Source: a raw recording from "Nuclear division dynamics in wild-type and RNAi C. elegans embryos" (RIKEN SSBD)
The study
A collection of 3D time-lapse recordings of early C. elegans embryos, either wild type or with one gene silenced by RNAi, made to measure nuclear division dynamics. This is one recording of many and was not chosen for what it shows, so it may be uneventful.

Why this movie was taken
It is one of the RNAi recordings, here of an embryo after RNAi of chc-1 (T20G5.1), the clathrin heavy chain gene. The record also holds a second chc-1 RNAi embryo and wild-type (N2) embryos. Imaging is label-free DIC, so there is no fluorescent marker and grey levels reflect optical relief. The six panels (three across, two down) are six focal planes of the same embryo, 3.5 µm apart, in reading order; a nucleus can pass from one panel to the next. Scale 0.158 µm per pixel. Anterior is not marked. There are 180 frames, 40 s apart, from 0 to 119.3 min; time since fertilisation is not recorded. Each frame was shrunk and divided by its median brightness, so changes in overall brightness cannot be interpreted. 27 frames are missing from this copy and are black; these are gaps in the file, not events. How strongly the gene was silenced is not stated.

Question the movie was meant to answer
When and where do nuclei divide in this chc-1 RNAi embryo, and do their timing and positions differ from wild type?

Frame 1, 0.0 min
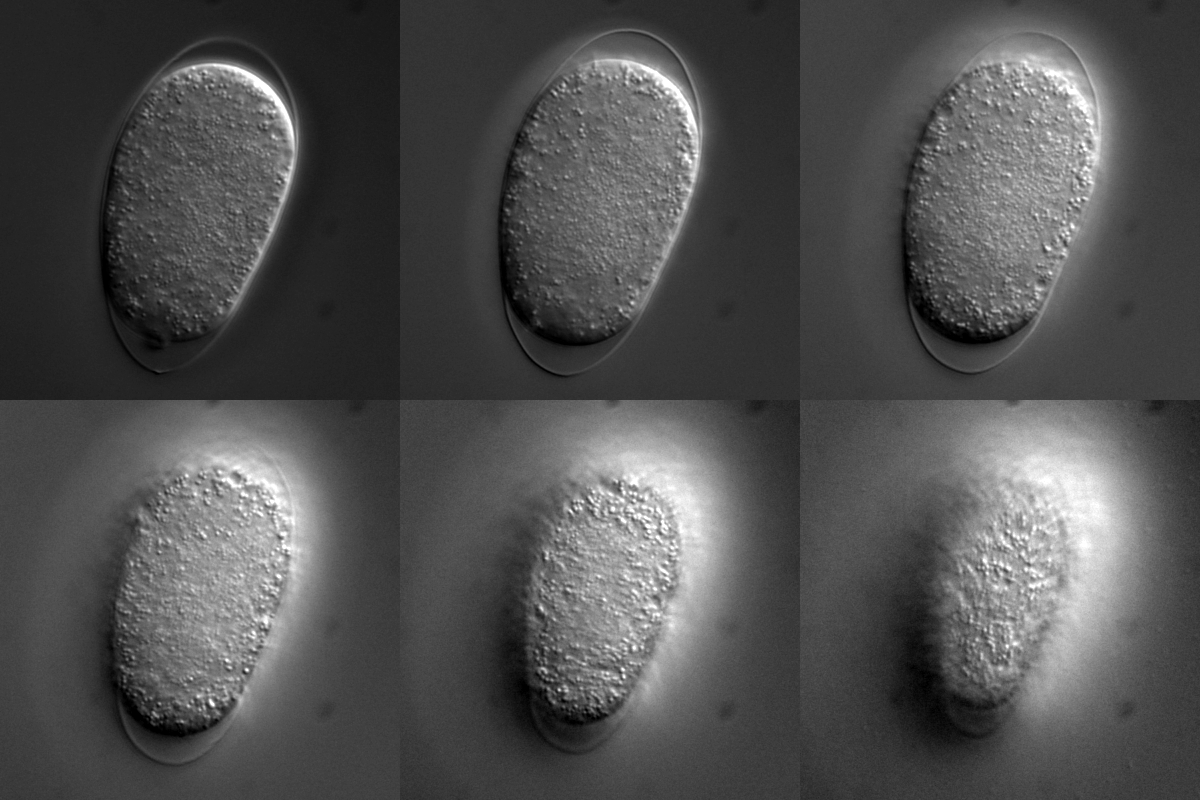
This is a single-celled C. elegans embryo, a zygote that has not yet cleaved: one uninterrupted cytoplasm spans all six planes, with no furrow. Normally the oocyte nucleus completes two meiotic divisions, extruding polar bodies, while the sperm brings in DNA and centrioles. The two pronuclei then form, meet and centre, and PAR polarity and cortical pulling on microtubules shift the spindle posteriorly, giving a larger AB and a smaller P1.

No pronucleus shows as a smooth, granule-free disc, so the embryo is probably in meiosis or just past it, although a small pronucleus between planes could be missed. The cell surface is smooth and withdrawn from the eggshell at both ends. A small dark body at the narrower end in the first plane could be a polar body, but one frame cannot establish that or which end is anterior.

Clathrin heavy chain coats endocytic vesicles. In other work it supports yolk uptake by oocytes, and its loss lowers actomyosin cortical tension and disturbs centrosome positioning. Coarse granules, probably largely yolk, lie mostly near the periphery around a finer-textured centre; this might reflect poor yolk loading, but needs wild-type comparison. The test is whether nuclei now form, centre and divide on time and in place.

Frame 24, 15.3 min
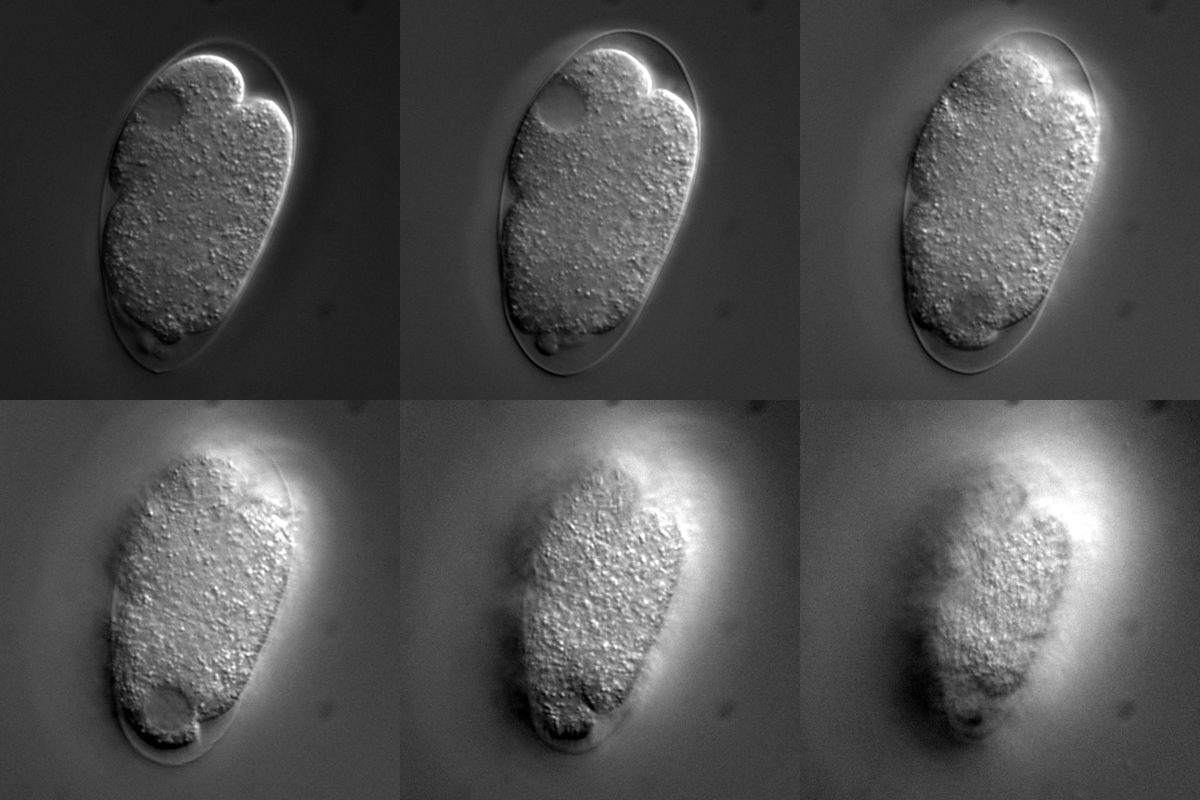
The zygote has left meiosis and is polarising, with no division yet. Two pronuclei are clear in the single cytoplasm by 12.0-12.7 min, the maternal one at the narrow end and the paternal one against the side cortex nearer the wide end. Both enlarge by 15.3 min as nuclear envelopes import protein and chromatin decondenses. The narrow-end pronucleus is probably maternal because it lies near a small round body outside the cell that is probably a polar body, making that end the likely anterior. The paternal one then shifts along the cortex toward the wide pole.

The cortex ruffles first at the narrow end by 5.3 min and then beside the wide end by 6.7 min, so contractility rises at both ends before the pronuclei are visible. By 15.3 min a mid-side notch and a deeper wide-end notch bracket the paternal pronucleus, probably an oblique pseudocleavage furrow. In wild type, sperm centrosomes relax nearby actomyosin, and cortical flow draws an off-axis pronucleus to the nearest pole. Contractility therefore persists despite chc-1 RNAi. Coarse granules now also fill the centre, so their earlier peripheral distribution is weak evidence of poor yolk loading.

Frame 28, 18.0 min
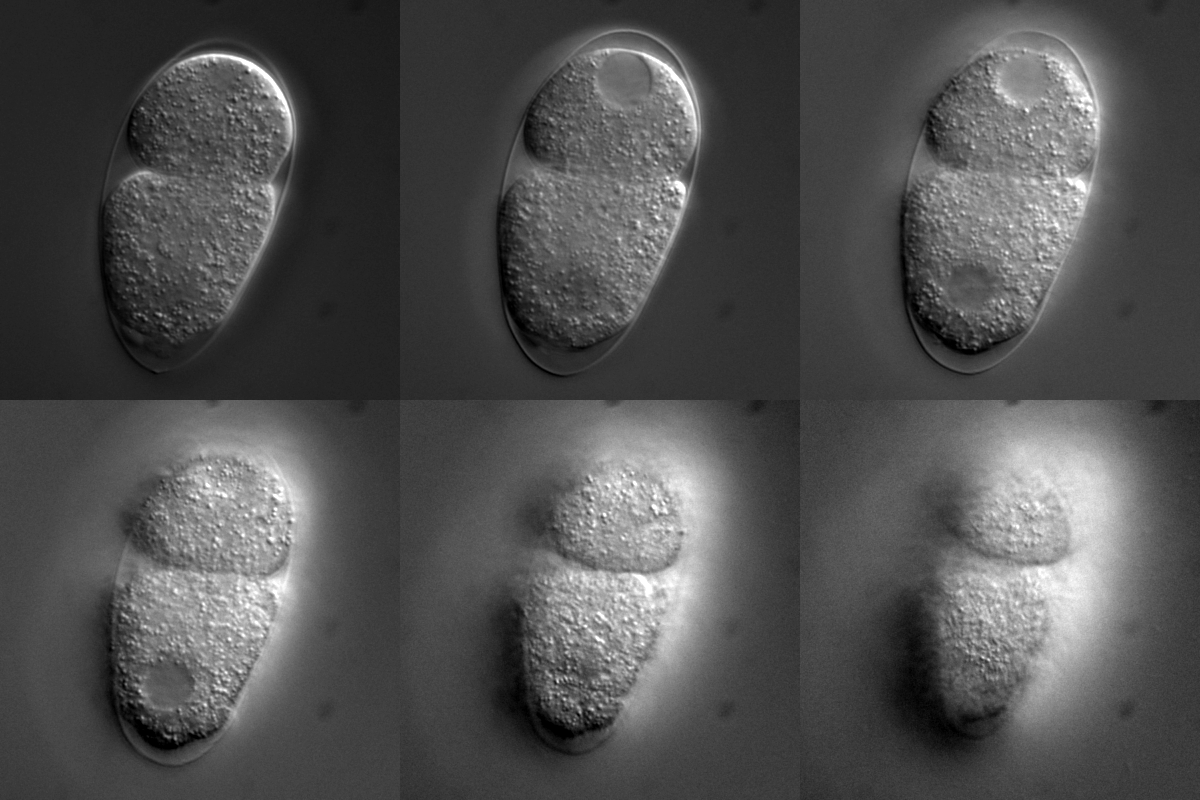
The zygote is still in its first cell cycle, and its polarity axis is swinging into line with its long axis. The paternal pronucleus slides from the side cortex to the wide pole, while the notch beside that pole travels down the flank to mid-length, opposite the nearly stationary notch. This rotation supports the oblique-pseudocleavage reading. In wild type, cortical flow and the pseudocleavage furrow together align the axis this way, so the wide end is now the probable posterior.

The furrow now looks almost like cytokinesis, crossing the cell completely in the deeper planes but leaving cytoplasm apparently continuous in the upper ones. Both pronuclei remain intact at opposite ends, and 2.7 min is too short for meeting, mitosis and division, so pseudocleavage fits better. Such deep ingression argues against a severe loss of contractility.

The anterior cortex has smoothed, and the maternal pronucleus has left it, probably beginning dynein-driven migration along sperm-aster microtubules. The furrow should relax before the pronuclei meet.

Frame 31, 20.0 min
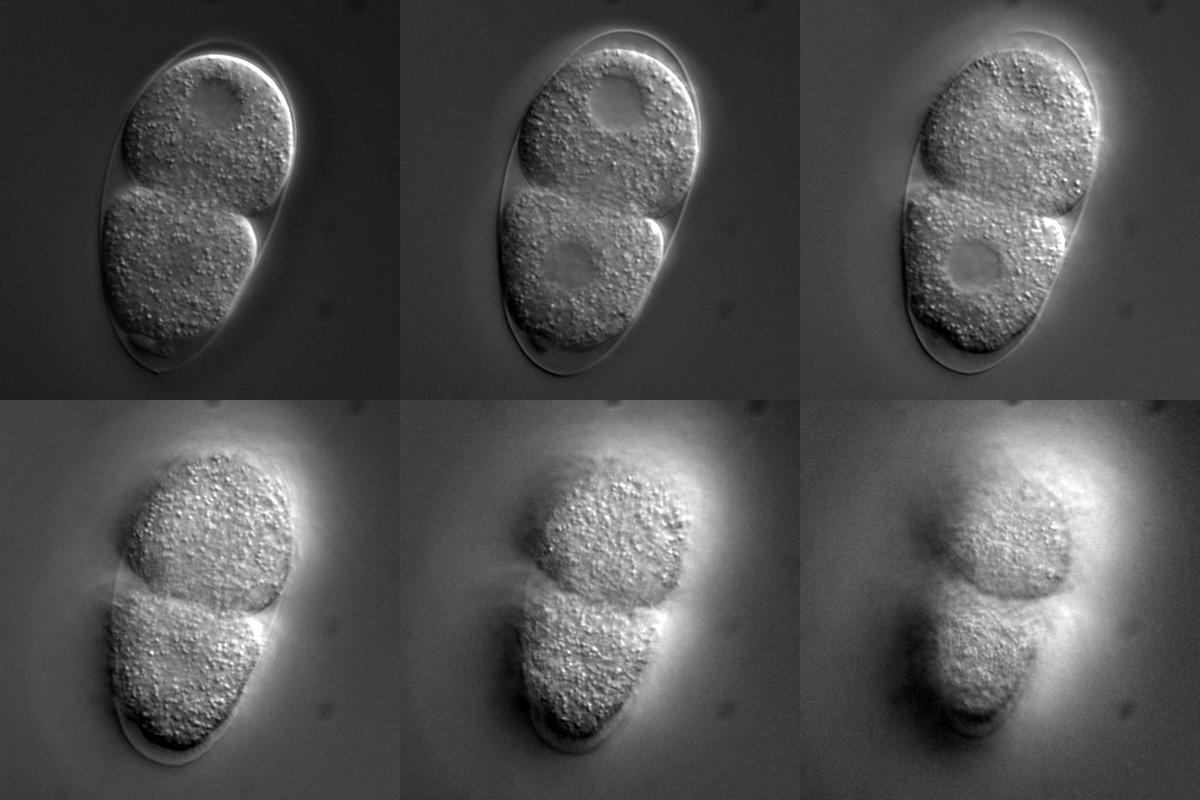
The zygote is bringing its pronuclei together while the pseudocleavage furrow is still engaged. The maternal pronucleus advances steadily from the anterior toward mid-cell. The paternal one has now left the posterior cortex, with its clearest change by 20.0 min, when it also shifts toward the first planes. In wild type, dynein carries the maternal pronucleus along microtubules of the sperm asters, while those asters, attached to the paternal pronucleus, carry it off the cortex. The same machinery probably works here, so gross pronuclear motility survives chc-1 RNAi. Both nuclei remain intact, round and about half a cell length apart, so mitosis has not begun.

The furrow has not relaxed. It slides anteriorly and tilts, one notch moving further than the other, so the smooth posterior domain enlarges at the anterior domain's expense. This fits continuing anterior-directed actomyosin flow. Its persistent asymmetry, with cytoplasm apparently continuous in the upper planes, again favours pseudocleavage over cytokinesis.

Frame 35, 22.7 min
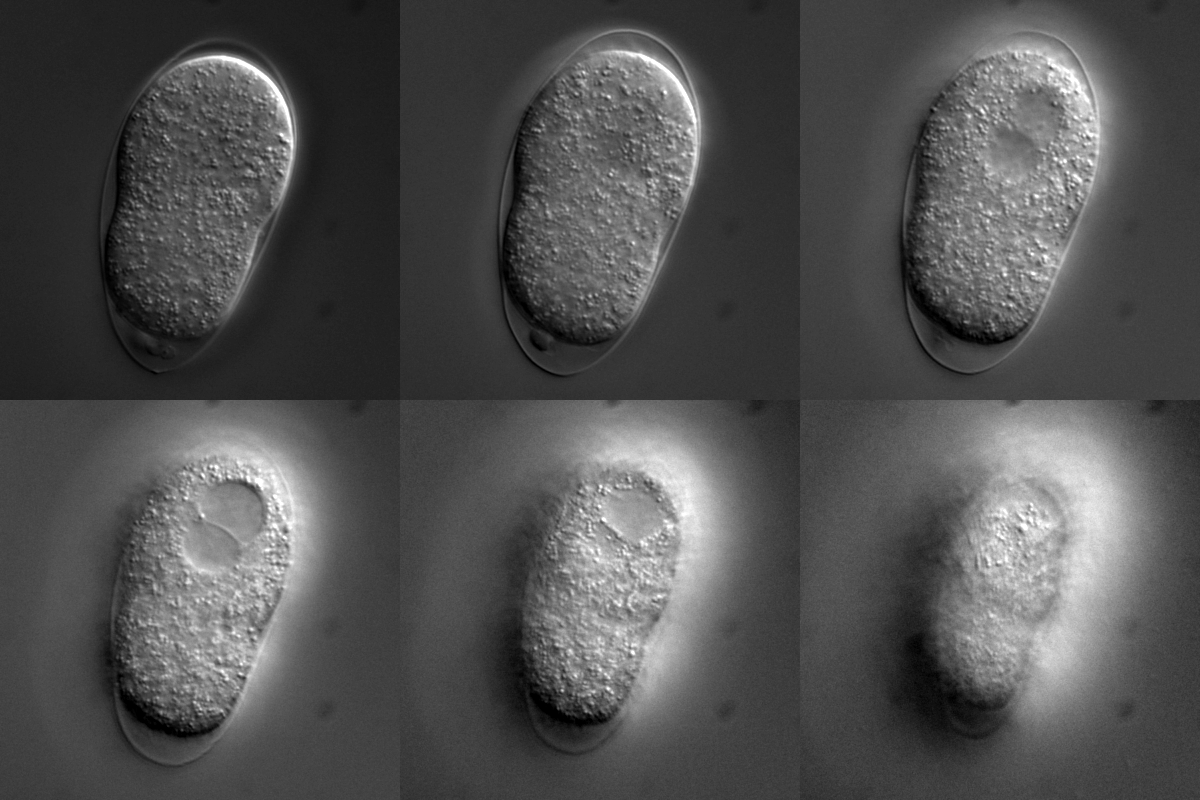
The zygote has brought its two pronuclei together in the probable posterior half, and the pseudocleavage furrow is relaxing as they meet. The maternal pronucleus creeps up to the furrow by 21.3 min, then jumps about a quarter of a cell length by 22.0 min, passing through the constriction. In wild type this late acceleration comes from dynein capturing more sperm-aster microtubules. By 22.7 min the pronuclei lie side by side, obliquely to the long axis, with a sharp boundary between them, so both envelopes probably remain intact.

The furrow has shrunk to shallow notches in one continuous cytoplasm, which settles that it was pseudocleavage, not cytokinesis.

The paternal pronucleus also sinks from the first plane at 21.3 min to about the fifth at 22.7 min, roughly 14 µm, and the maternal one follows to the fourth. Both stay in the posterior half, so the earlier departure from the cortex was not yet sustained centring. Aster forces, cytoplasmic flow as the furrow relaxes, or the cell rolling inside its shell could each carry them. The polar-body candidate keeps its depth, but it lies outside the cell and cannot exclude rolling. Pronuclear meeting thus survives chc-1 RNAi; centration is the next test.

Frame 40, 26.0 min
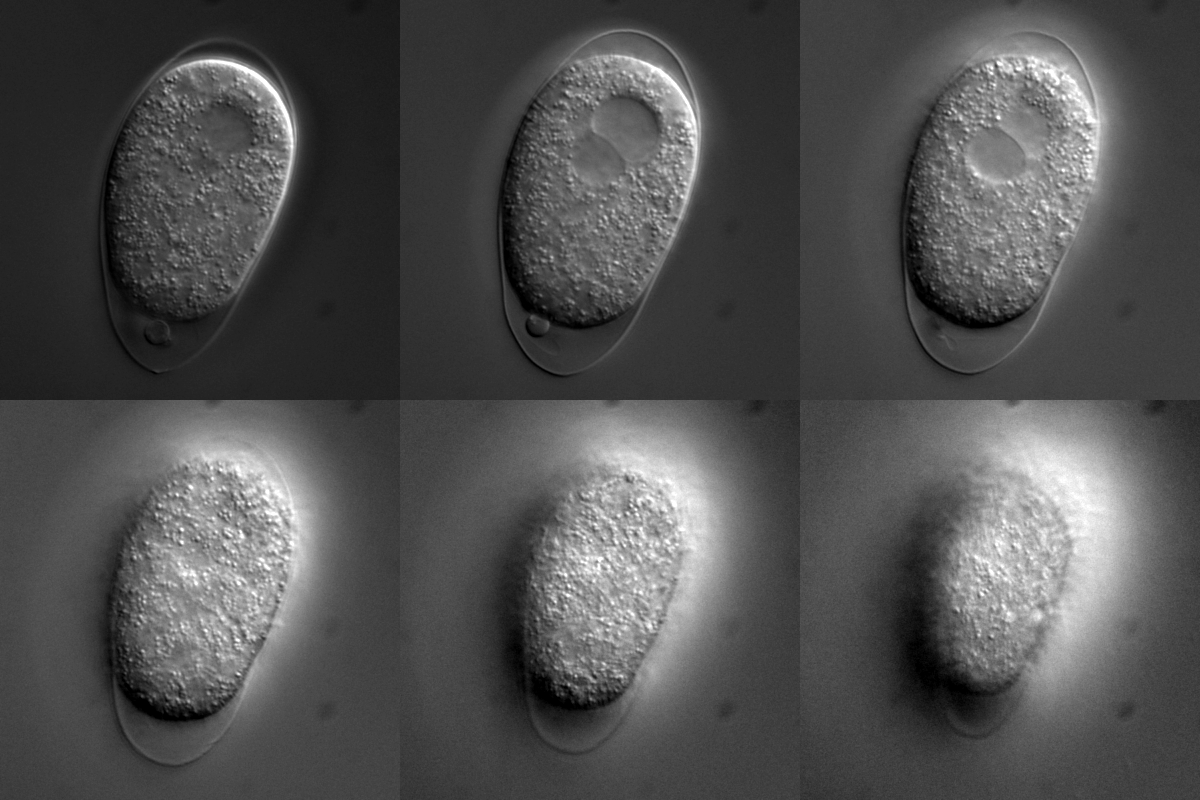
The zygote has recovered a smooth outline, and its joined pronuclei are turning before mitosis. The furrow notches disappear by 24.0 min as the cell becomes broader and shorter, retracting from the anterior eggshell. Contractility is therefore relaxing after polarisation.

The pronuclear pair rises from the fourth and fifth planes to the second and third by 23.3 min and reaches the first two by 24.0 min, then settles back slightly. This reverses the earlier descent within about 1.3 min, and the pair moves as one unit, so bulk cytoplasmic movement or rolling is as likely as aster forces.

Centring is modest: the pair moves only a little anteriorly and remains in the posterior half. From 24.7 min, and most clearly by 26.0 min, the pair turns obliquely, leaving the maternal pronucleus deeper than the paternal one. In wild type, centrosomes lie at the pronuclear interface and dynein turns this complex to align the future spindle; this is probably that rotation beginning. The distinct interface suggests both envelopes persist.

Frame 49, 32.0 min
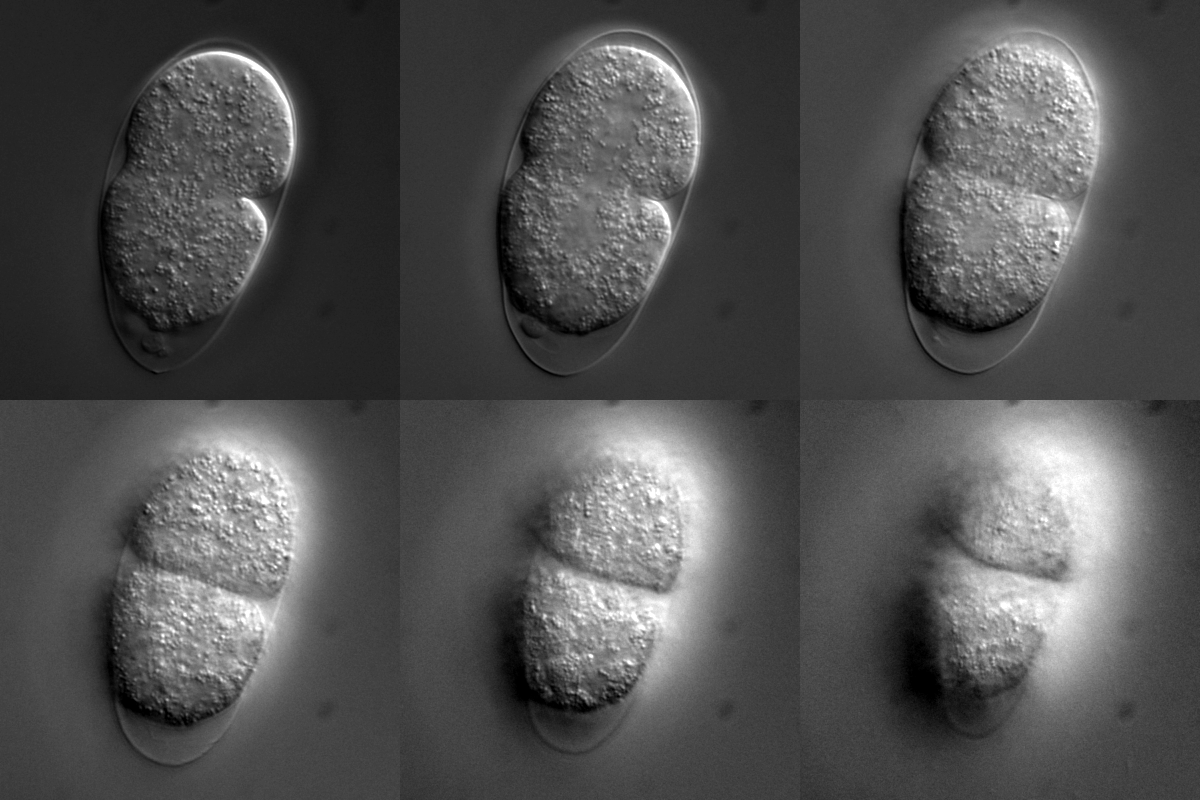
The zygote has gone through mitosis and is now in its first cytokinesis. The pronuclei stay joined but distinct at 26.7 min. By 28.0 min they have merged into a smaller, fading disc about 40% of the cell length from the posterior end, and by 29.3 min only a granule-poor patch remains, so envelope breakdown probably came at about 27–28 min. That late anterior shift shows centration continued into mitotic entry. Dynein pulling on aster microtubules probably drove it.

The furrow is barely suggested at 30.7 min. By 32.0 min it spans the deeper planes but leaves a cytoplasmic bridge in the first two, notched more deeply on one flank. Eccentric closure of the actomyosin ring is also common in wild type. A granule-free centre with radiating granules in each half marks separated asters, excluding another pseudocleavage. No daughter nucleus is visible yet.

The future anterior cell (AB) looks only modestly larger than P1. Spindle assembly, separation and contractility thus survive chc-1 RNAi, though subtle positioning defects need wild-type comparison.

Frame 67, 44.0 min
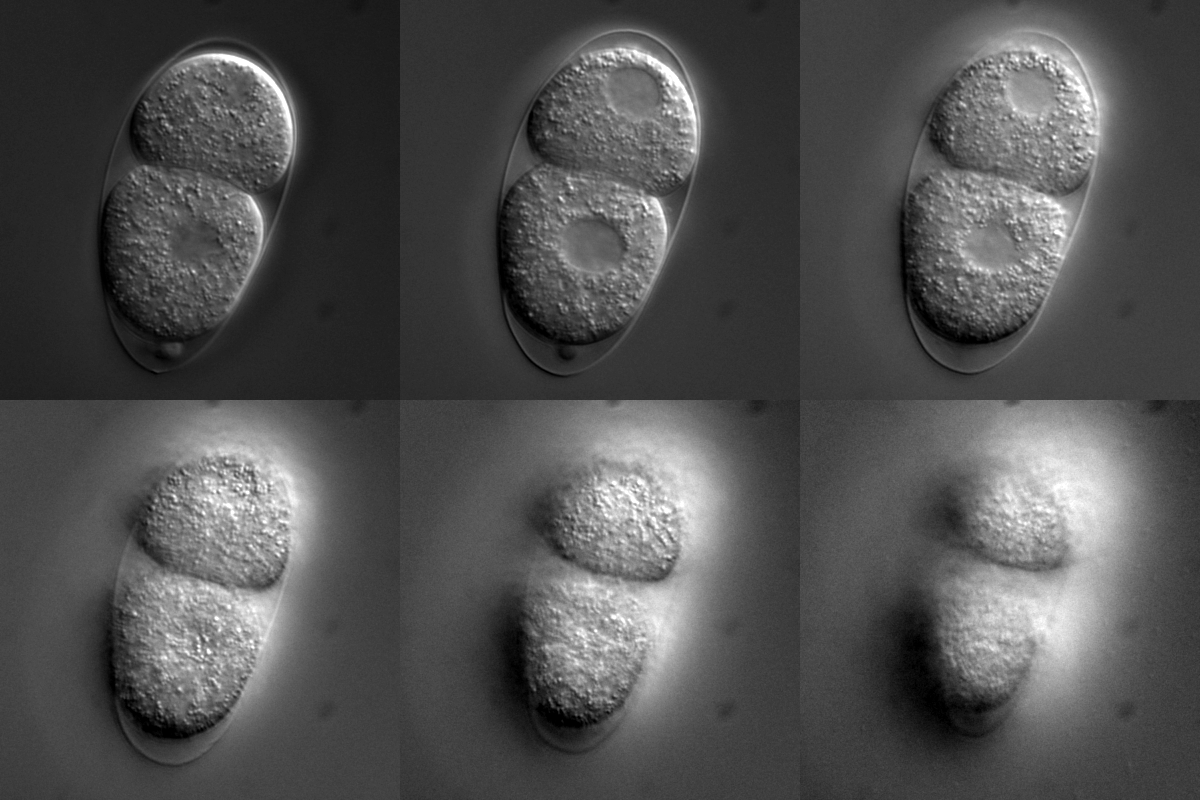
The embryo has completed its first division and is in a long second cell cycle. The cleavage plane separates AB from P1 by 34.0 min, closing the bridge. Daughter nuclei are distinct by 36.0 min and swell through 44.0 min as rebuilt envelopes import protein and chromatin decondenses. AB, the cell at the polar-body end, now looks clearly larger than P1 and carries the larger nucleus, strengthening the anterior assignment.

The AB nucleus starts near the new boundary and settles centrally by 44.0 min, probably through dynein pulling on centrosomal microtubules. The P1 nucleus stays near mid-cell until about 40 min, roughly 28% of the egg length from the posterior end, then moves close to the posterior cortex, at 17-18% by 43-44 min. This is normal behaviour: in all four N2 recordings of this dataset the P1 nucleus makes the same excursion, to 14-20%, before returning. P1's centrosomes, next to the nucleus, are probably being drawn toward the posterior cortex. The movement therefore gives no sign of abnormal cortical pulling after chc-1 RNAi.

AB tapers anteriorly around 36-38 min, then rounds up. Both nuclei remain intact, so neither cell shows envelope breakdown yet.

